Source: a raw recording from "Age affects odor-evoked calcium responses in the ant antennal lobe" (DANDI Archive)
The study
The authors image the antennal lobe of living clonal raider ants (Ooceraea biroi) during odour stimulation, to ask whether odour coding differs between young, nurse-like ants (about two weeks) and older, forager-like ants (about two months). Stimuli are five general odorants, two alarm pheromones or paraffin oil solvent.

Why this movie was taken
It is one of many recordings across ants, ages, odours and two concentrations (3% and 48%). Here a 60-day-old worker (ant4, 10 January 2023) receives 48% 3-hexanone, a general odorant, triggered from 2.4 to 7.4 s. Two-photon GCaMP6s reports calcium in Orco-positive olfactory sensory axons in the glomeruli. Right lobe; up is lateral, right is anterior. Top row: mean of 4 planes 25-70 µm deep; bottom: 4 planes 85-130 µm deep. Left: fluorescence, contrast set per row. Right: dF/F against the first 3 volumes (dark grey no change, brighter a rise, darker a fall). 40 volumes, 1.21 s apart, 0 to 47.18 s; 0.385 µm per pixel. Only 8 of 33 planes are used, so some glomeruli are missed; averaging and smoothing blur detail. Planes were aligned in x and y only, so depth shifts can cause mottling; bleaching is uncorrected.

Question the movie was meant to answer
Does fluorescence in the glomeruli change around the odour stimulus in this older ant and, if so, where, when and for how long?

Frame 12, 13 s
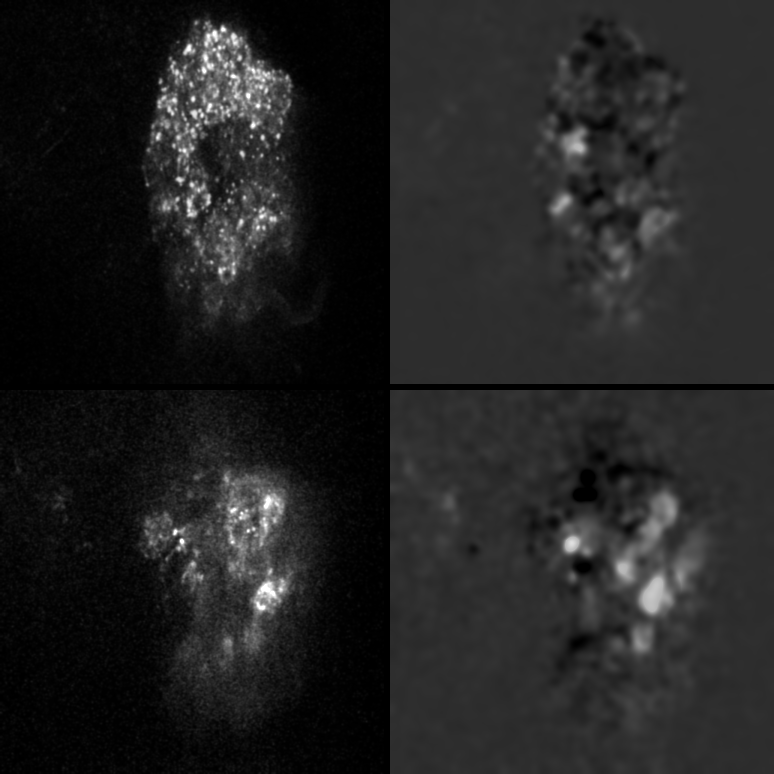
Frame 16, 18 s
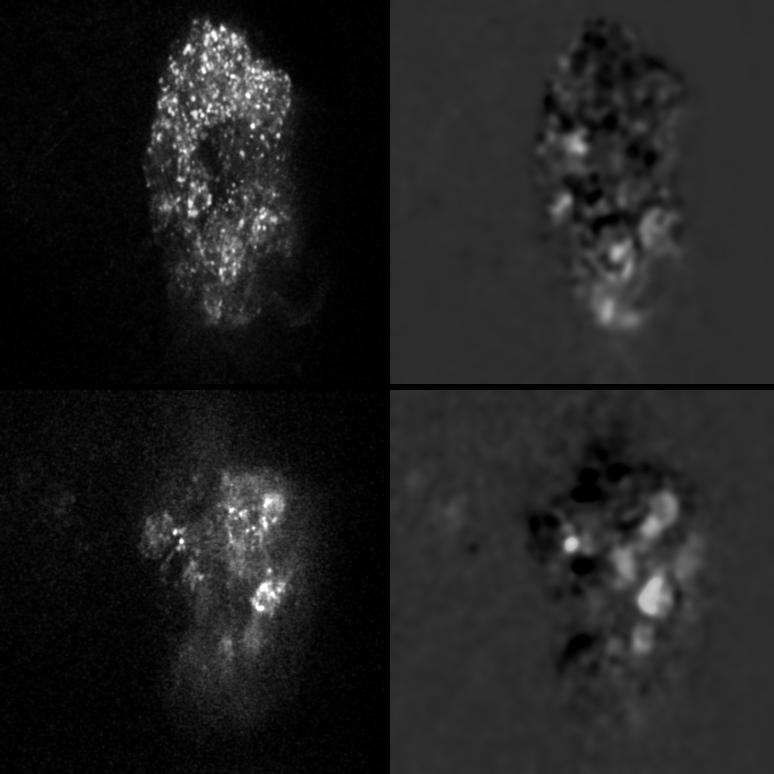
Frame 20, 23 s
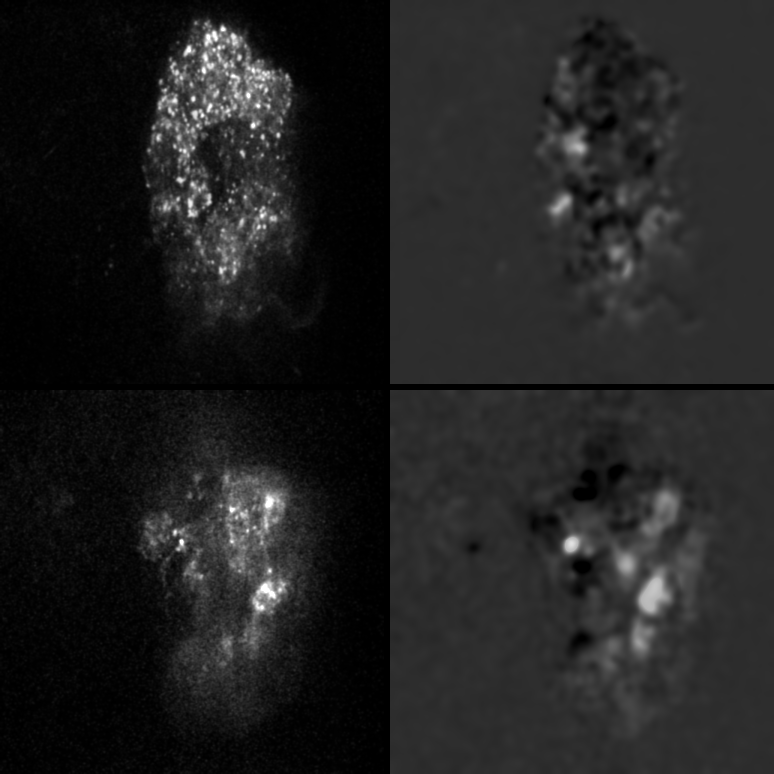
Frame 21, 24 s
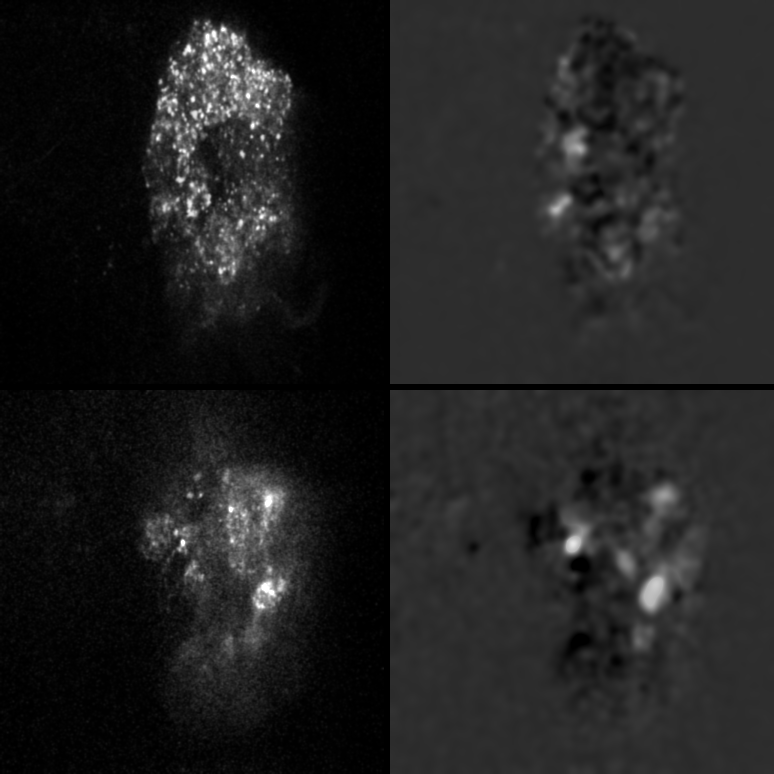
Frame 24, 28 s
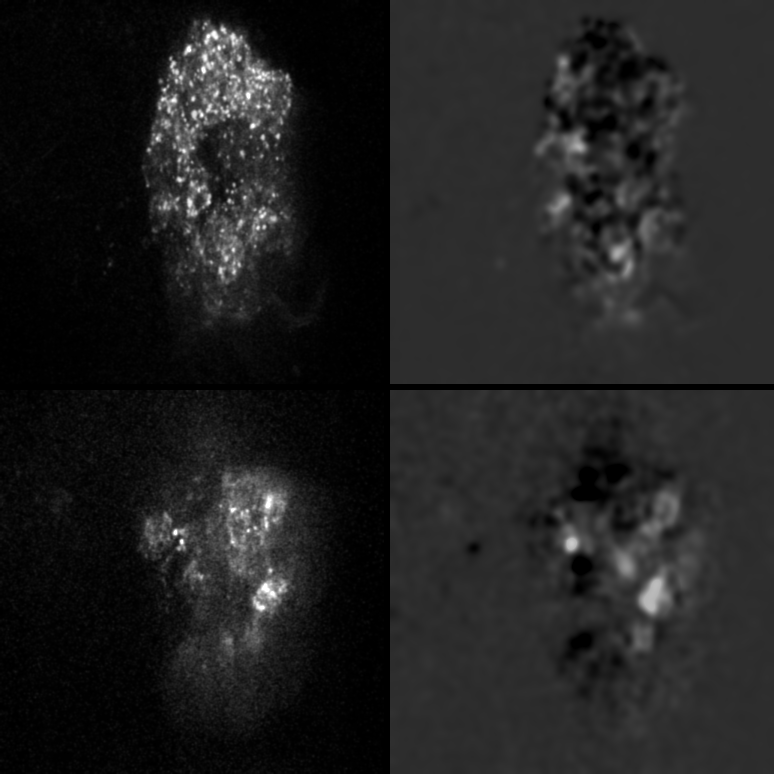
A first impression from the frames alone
The main cluster's decline looks like a plateau followed by a near-linear fall, not an exponential decay. Seen, using the values in the notes: about 107% at 10.9 s, 97% at 13.3 s, just over 85% at 23.0 s, 60% at 35.1 s, 49% at 41.1 s and 34% at 46.0 s. The loss per 12 s does not slow as the signal falls, and may even quicken. Known: simple indicator or calcium clearance should slow as it proceeds. Inference: the input or indicator may be near saturation at 48% odour, residual odour may be removed at a fixed rate by a saturated enzyme or transporter, or firing may be sustained and then wane. Bleaching or depth drift could steepen the late part.

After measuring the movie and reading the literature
Straight-line fading depends on frames after depth shift
After a strong 5-second odour pulse, the brightest odour-responding spot in one ant's brain stayed high and then faded almost in a straight line, but the straightness vanishes when only images taken at one tissue depth are compared, and a second trial in the same ant did not repeat it.

An ant was given a five-second pulse of 48% 3-hexanone while calcium was imaged in its olfactory sensory axons. The first reader saw the deep anterior cluster hold a plateau and then fall at a constant rate. The numbers hold for one bright glomerulus, but the shape does not survive the most direct check.

That check compares only volumes at one tissue depth. The brain shifts as the plateau begins and returns to its starting depth from about 40 s. Within the shifted state (frames 10-20 and 24-33) a line and an exponential fit the glomerulus about equally, a difference of 0.1-2.5. A true line would have passed 4 in 65% of test patches, so this is evidence against, not disproof. The preference for a line rests on the last seven volumes.

Over all frames dF/F falls from 107 to 86, 60 and 35% at 10.9, 23, 35 and 46 s, and a line wins by 11.7 AICc units, 7.7 after bleach correction and 4.2 after double correction. Quiet tissue in this movie rarely produces such a preference from a true exponential (0.5%), but solvent-trial drift does so in 16% of patches. A linear depth correction leaves the preference intact, in conflict with the depth-matched result.

Nor is the shape general. After corrections, 3 of 19 responding regions in four 3-hexanone movies favour a line, 5 favour an exponential and 11 are undecided. The matched glomerulus in the same ant's second trial is undecided. Averaging four planes, aligning only in x and y, and smoothing could themselves have produced the straightness, by mixing tissue as depth changes.

What is seen in 4 of 4 3-hexanone movies is a response outlasting the odour by tens of seconds, with decay rates differing between glomeruli. That fits glomerulus-specific input, such as lingering odour or slow receptor shut-off, rather than one indicator time constant. The cause is untested. Indicator saturation is unlikely but not excluded: a glomerulus reaching about 161% in another ant decays exponentially. Fixed-rate removal has no specific support. Earlier-rising patches fall later in three of four movies, and the fourth goes the other way.

The source paper plots time courses according to its captions, but the methods read use peak and area, and no decay-shape statement was found. Prolonged calcium in Drosophila sensory axons is already described in PMC5960692. This is best treated as a weak, unreplicated instance of a known kind.

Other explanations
1. Depth drift plus bleaching create the straight line from an exponential: about 35%. For: the preference disappears within one depth state (0.1-2.5); depth reverts in the late fall; preference shrinks with stronger bleach correction; solvent-trial drift added to a true exponential gives >=11.7 in 16% and >=7.7 in 21% of patches. Against: the main movie's own quiet patches give that in only 0.5% and 2.9%; the depth covariate barely changes the fit; fewer frames and a shorter span also lower power (a true line passes 4 in 65%, against 84% with all frames); a clear line occurs in another ant's glomerulus.
2. GCaMP6s near saturation: about 6%. For: could hold a plateau. Against: in rec_16046473 a glomerulus peaking at ~161% decays exponentially; the paper's processing caps fold change only at 4. dF/F is diluted by out-of-focus light, so local saturation is not excluded.
3. Fixed-rate odour removal by a saturated enzyme or transporter: about 3%. For: near-constant loss. Against: no specific evidence. Untested.
4. Sustained firing that then wanes, as a separate cause: about 6%. Cannot be separated without spikes.

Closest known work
Nearest opened: PMC5960692 (passages), Drosophila ORN-axon calcium after 10 s odours, with 'prolonged' responses outlasting the stimulus and odour-specific post-stimulus patterns. Same: post-stimulus sensory-axon calcium with varied dynamics. Differs: species and indicator. Left as new: only the species, and the decay shape, which is not established here.
PMC11265976 (opened): the same recordings; time courses plotted, peak and area reported, no decay-shape analysis in the passages read.
PMC11449909 (opened): prolonged ORN firing reported in many insects; moth sustained activity possibly from device release, adherence to sensilla or persistent receptor opening. Differs: pheromone, spikes and field potential.
PMC6038709 (passages): the CALX exchanger shapes calcium decay in Drosophila OSNs; percentage decay, no line fit in the passages read.
PMC5138832 (passages): GCaMP kinetics; ATP-evoked GCaMP6f decay t1/2 9.4 s in HEK cells.
PMC3414785, PMC2649447 (search results only): esterase and odour-deactivation work.

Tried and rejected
- Fluorescence panel for the brightest ROI: clipped at peak.
- Pooled-mask fits: secondary only, same clipping. They favour a line in the main movie (16-28), an exponential in rec_16042843 raw (10-14), though a line by 3-6 there with the depth covariate.
- Free-asymptote exponential on the main pooled trace: degenerates to a line.
- Linear depth covariate as sufficient correction: contradicted by the depth-matched fit.
- Rise/fall ordering as proof of compression: fails in rec_16046473.
- rec_16046473 raw pooled decay looks non-exponential to zero; bleach correction restores the exponential, showing how bleaching can mimic this finding.
- The bright position near the isopropanol spot in the main movie was not used: it switches with depth.
- No search located the authors' earlier imaging paper (their ref. 18), so it was not read.

